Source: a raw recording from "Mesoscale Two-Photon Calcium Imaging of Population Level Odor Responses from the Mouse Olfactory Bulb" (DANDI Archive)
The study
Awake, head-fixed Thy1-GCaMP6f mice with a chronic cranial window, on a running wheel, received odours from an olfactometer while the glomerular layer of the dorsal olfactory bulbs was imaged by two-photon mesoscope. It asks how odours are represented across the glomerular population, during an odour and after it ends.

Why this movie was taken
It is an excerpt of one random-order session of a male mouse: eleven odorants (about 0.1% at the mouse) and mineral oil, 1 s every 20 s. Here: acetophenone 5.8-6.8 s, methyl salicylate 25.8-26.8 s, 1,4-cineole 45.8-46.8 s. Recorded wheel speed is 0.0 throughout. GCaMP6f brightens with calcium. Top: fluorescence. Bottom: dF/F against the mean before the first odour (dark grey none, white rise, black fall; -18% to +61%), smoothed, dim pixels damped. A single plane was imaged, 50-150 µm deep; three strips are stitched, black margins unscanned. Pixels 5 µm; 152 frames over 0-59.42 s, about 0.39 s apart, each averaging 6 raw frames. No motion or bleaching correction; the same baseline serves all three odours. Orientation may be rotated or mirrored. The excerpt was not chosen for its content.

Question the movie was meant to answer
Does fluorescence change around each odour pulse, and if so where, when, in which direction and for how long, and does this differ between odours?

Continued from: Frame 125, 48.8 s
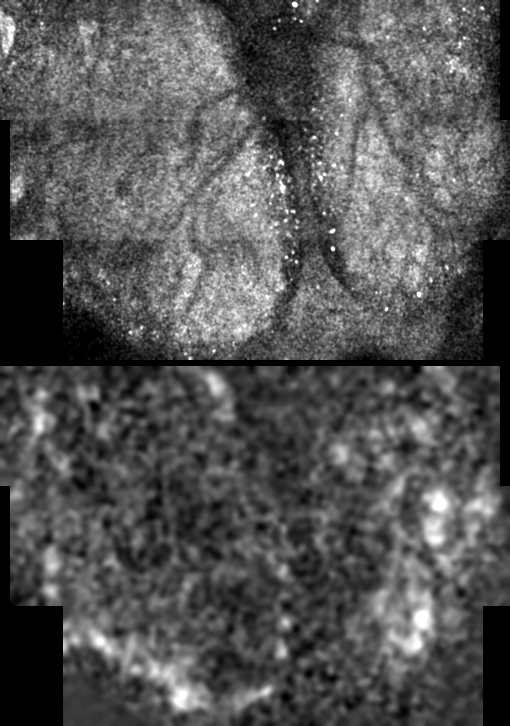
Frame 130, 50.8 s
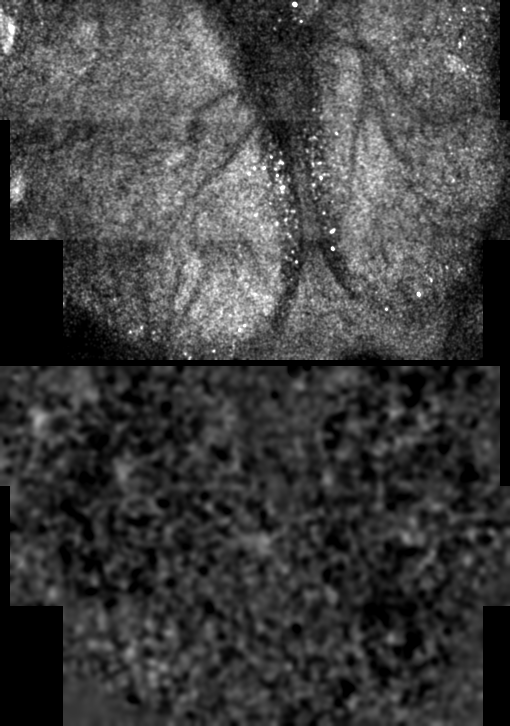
The bulbs' shared swing peaks at 49.2 s, 2.4 s after cineole, at about 12% and 16%, then declines over the next second. The forked-vessel bulb brightens from its flank across most of its width, while the opposite bulb brightens along its end rim and lateral edge and in a streak on its medial edge, as it did before cineole. About 60% of the rise remains at 49.6 s and about 6% of dF/F at 50.0 s, with a patch near the end of the forked-vessel bulb and rim spots fading last. A shared burst of mitral and tufted input followed by GCaMP6f decay could do this. The map matches the 44.5-44.9 s event and the vessels stay in place, which favours the same glomeruli firing again, although movement at the rims may contribute.

A spot at the partner cineole site brightens again at 49.2 s and is faintly visible at 50.4 s. The same place also lit up at 44.9-45.3 s, before the odour, so it seems to join the shared swings and is not evidence of continued cineole drive.

At 50.8 s both bulbs drop about 4-5% below baseline without selective sites, and the tissue between them falls similarly, so this is weak evidence for post-odour inhibition.

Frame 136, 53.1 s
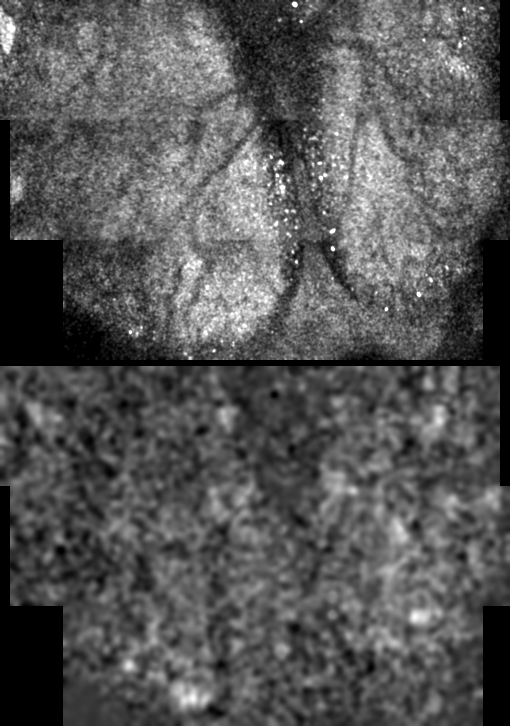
The bulbs recover from their post-cineole dip and begin another shared rise. Both are mostly below baseline at 50.8 s. The deepest drop, on the flank toward the end of the forked-vessel bulb, lingers to 51.5 s and has largely lifted by 51.9 s. Activity then stays near the pre-odour mean until 53.1 s, when most of the forked-vessel bulb brightens by about 11% on average, and the opposite bulb more patchily by about 7%.

Two compact sites are more credible than this shading, because each is already visible at 52.7 s and stronger at 53.1 s: one near the opposite bulb's end, in the region that burst repeatedly at 32-37 s, and one on the forked-vessel bulb's flank, where raw fluorescence also shows a bright patch. At 6.3 s after offset, these are probably spontaneous or sniff-driven mitral and tufted tuft activity rather than cineole afteractivity. The vessels neither move nor clearly change contrast as the glow rises, so a depth shift need not be invoked, and the reversing dip remains weak evidence for inhibition.

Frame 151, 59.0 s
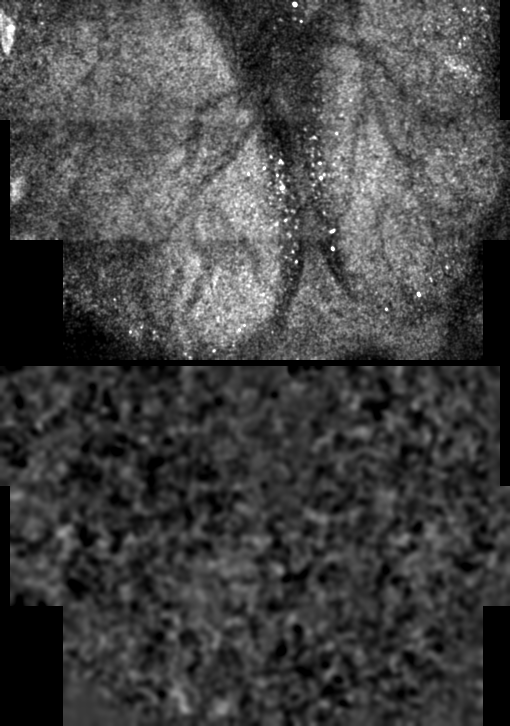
The bulbs go through one more large shared event and then sink to a broad drop, with no lasting cineole pattern. At 54.7 s, 7.9 s after offset, the forked-vessel bulb jumps to about 18% above baseline in many glomerulus-sized patches along its lateral flank and end, and the opposite bulb to about 11%, mainly along its end and lateral rims and medial edge. The patches are largely those of the 44.5-45.3 and 48.8-49.2 s events. At 55.1 s the flank has faded to a jagged streak and a diffuse glow, which lasts to 55.9 s. The same glomeruli firing together again, as in a bout of strong sniffing or an arousal change, fits this best; the vessels do not shift, but a depth change at the rims cannot be excluded.

The signal then wavers, mostly above the pre-odour mean, until it falls about 2% below it at 59.0 s, 12.2 s after offset. Such a small shared drop is no sign of late inhibition. The forked-vessel bulb's compact flank site is gone by 54.3 s, and the opposite bulb's end flickers repeatedly at 55.5-57.8 s, plausibly spontaneous tuft bursts.

All three odours, acetophenone, methyl salicylate and cineole, each recruited a different set of sites, mostly brief with a few slower. With one trial each, selectivity remains provisional.

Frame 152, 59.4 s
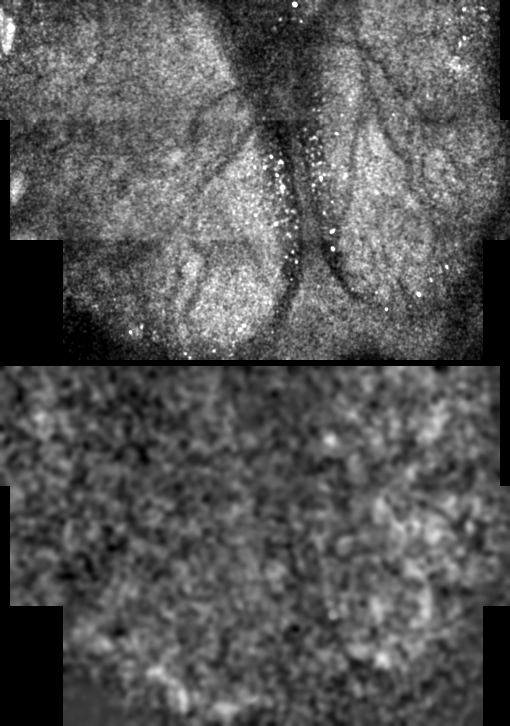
Within one sample the bulbs rebound from the drop at 59.0 s into another shared rise, 12.6 s after cineole and with no odour present. The forked-vessel bulb brightens by about 12%, mainly along its lateral half, in patches and curved bands about the size of glomeruli and their borders, while the opposite bulb brightens by about 7%, chiefly along its end rim.

A dip followed by a flank rise also occurred at 43.7-44.1 s, before cineole, and at 48.4-48.8 s, after it, and a similar flank rise came without a preceding dip at 54.7 s, so this is a recurring state of the preparation rather than odour afteractivity. The map of patches partly repeats those events. A strong sniff or arousal change exciting many mitral and tufted tufts together would do this; a depth shift at the curved flanks could contribute, but no vessel displacement shows it.

One compact spot near the midline in the forked-vessel bulb is more discrete, but the recording stops before its persistence can be tested.

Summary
In the olfactory bulb, sensory axons sharing a receptor converge on glomeruli and excite mitral and tufted tufts, while local interneurons restrain them. GCaMP6f here probably reports mainly those tufts. Before odour, both bulbs already showed brief isolated flashes and broad swings of a few percent. Acetophenone (5.8-6.8 s) recruited five compact sites: two in the forked-vessel bulb from 6.3 s and three on the opposite bulb's lateral edge, about 90-140% up at 6.7 s. Three faded within about a second of offset; two lateral ones lasted until about 9-10 s.

Methyl salicylate recruited other sites in both bulbs by 26.4 s. Most were gone by 27.9 s, but one lateral site in the forked-vessel bulb peaked at 26.8-27.5 s and lasted until about 31.9 s. 1,4-Cineole recruited a third set at 46.4 s, led by two medial sites in the opposite bulb; one remained about 50% up until about 48.8 s. Between odours, spots near that bulb's end flickered repeatedly. Large shared flank events straddled cineole, at 44.1-45.3, 48.8-49.6 and 54.7-55.1 s, and another began at 59.4 s. They repeated much the same map, also seen more weakly at 20.9-21.2 and 31.9-32.3 s. Vessels stayed in place throughout, so sideways movement does not explain them, though a small depth shift is not excluded.

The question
Largely answered, with one trial each. Compact sites rose during acetophenone (6.3-6.7 s), methyl salicylate (26.0-26.4 s) and cineole (46.4-46.8 s), within about 0.2-0.9 s of nominal onset and in different places. Most faded within about a second of offset; lateral acetophenone sites outlasted their pulse by about 3 s, a methyl salicylate site by about 5 s and a cineole site by about 2 s.

Falls were broad. Most, as at 43.7 s, came without odour and were shared by tissue between the bulbs. The dip during methyl salicylate (26.4-27.2 s, about 6-13% across most of the opposite bulb) differs: it was largely one-sided and ended as the brief sites faded. Odour-evoked inhibition is a plausible cause but is not established. Shared rises before cineole (44.1-45.3 s) and long after it (54.7, 59.4 s) show that timing alone does not prove an odour response. Without repeats or motion correction, odour selectivity stays provisional.

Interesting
1. The lateral methyl salicylate site held its peak after offset while its neighbours faded, and one lateral acetophenone site also lingered. Their tufts may receive input from sensitive receptors sensing residual odour, or may sustain their own depolarization. I am confident of the slow timing, but not of its cause. Repeated trials at several concentrations, with odour concentration measured at the nose and sensory axon terminals imaged separately, could distinguish these.

2. Both bulbs repeatedly brightened along their flanks in nearly the same pattern of glomerulus-sized patches (44.1-45.3, 48.8-49.6, 54.7-55.1 and, more weakly, 59.4 s), with the wheel still and the vessels in place. This is probably the same glomeruli driven together by strong sniffs or arousal, but depth movement of curved rims could mimic part of it. Respiration and pupil recordings, volumetric imaging and a calcium-insensitive red marker would test it.

3. Some places that responded to an odour also flashed before it: the medial methyl salicylate spot at 20.1 s, and the strongest cineole site at 13.8 s. Spontaneous activity may recruit odour-responsive glomeruli, as ongoing glomerular activity in awake mice suggests (PMC13116878). My confidence is moderate to low, because each was a brief event. Long motion-corrected, odour-free recordings aligned to odour maps would test this.

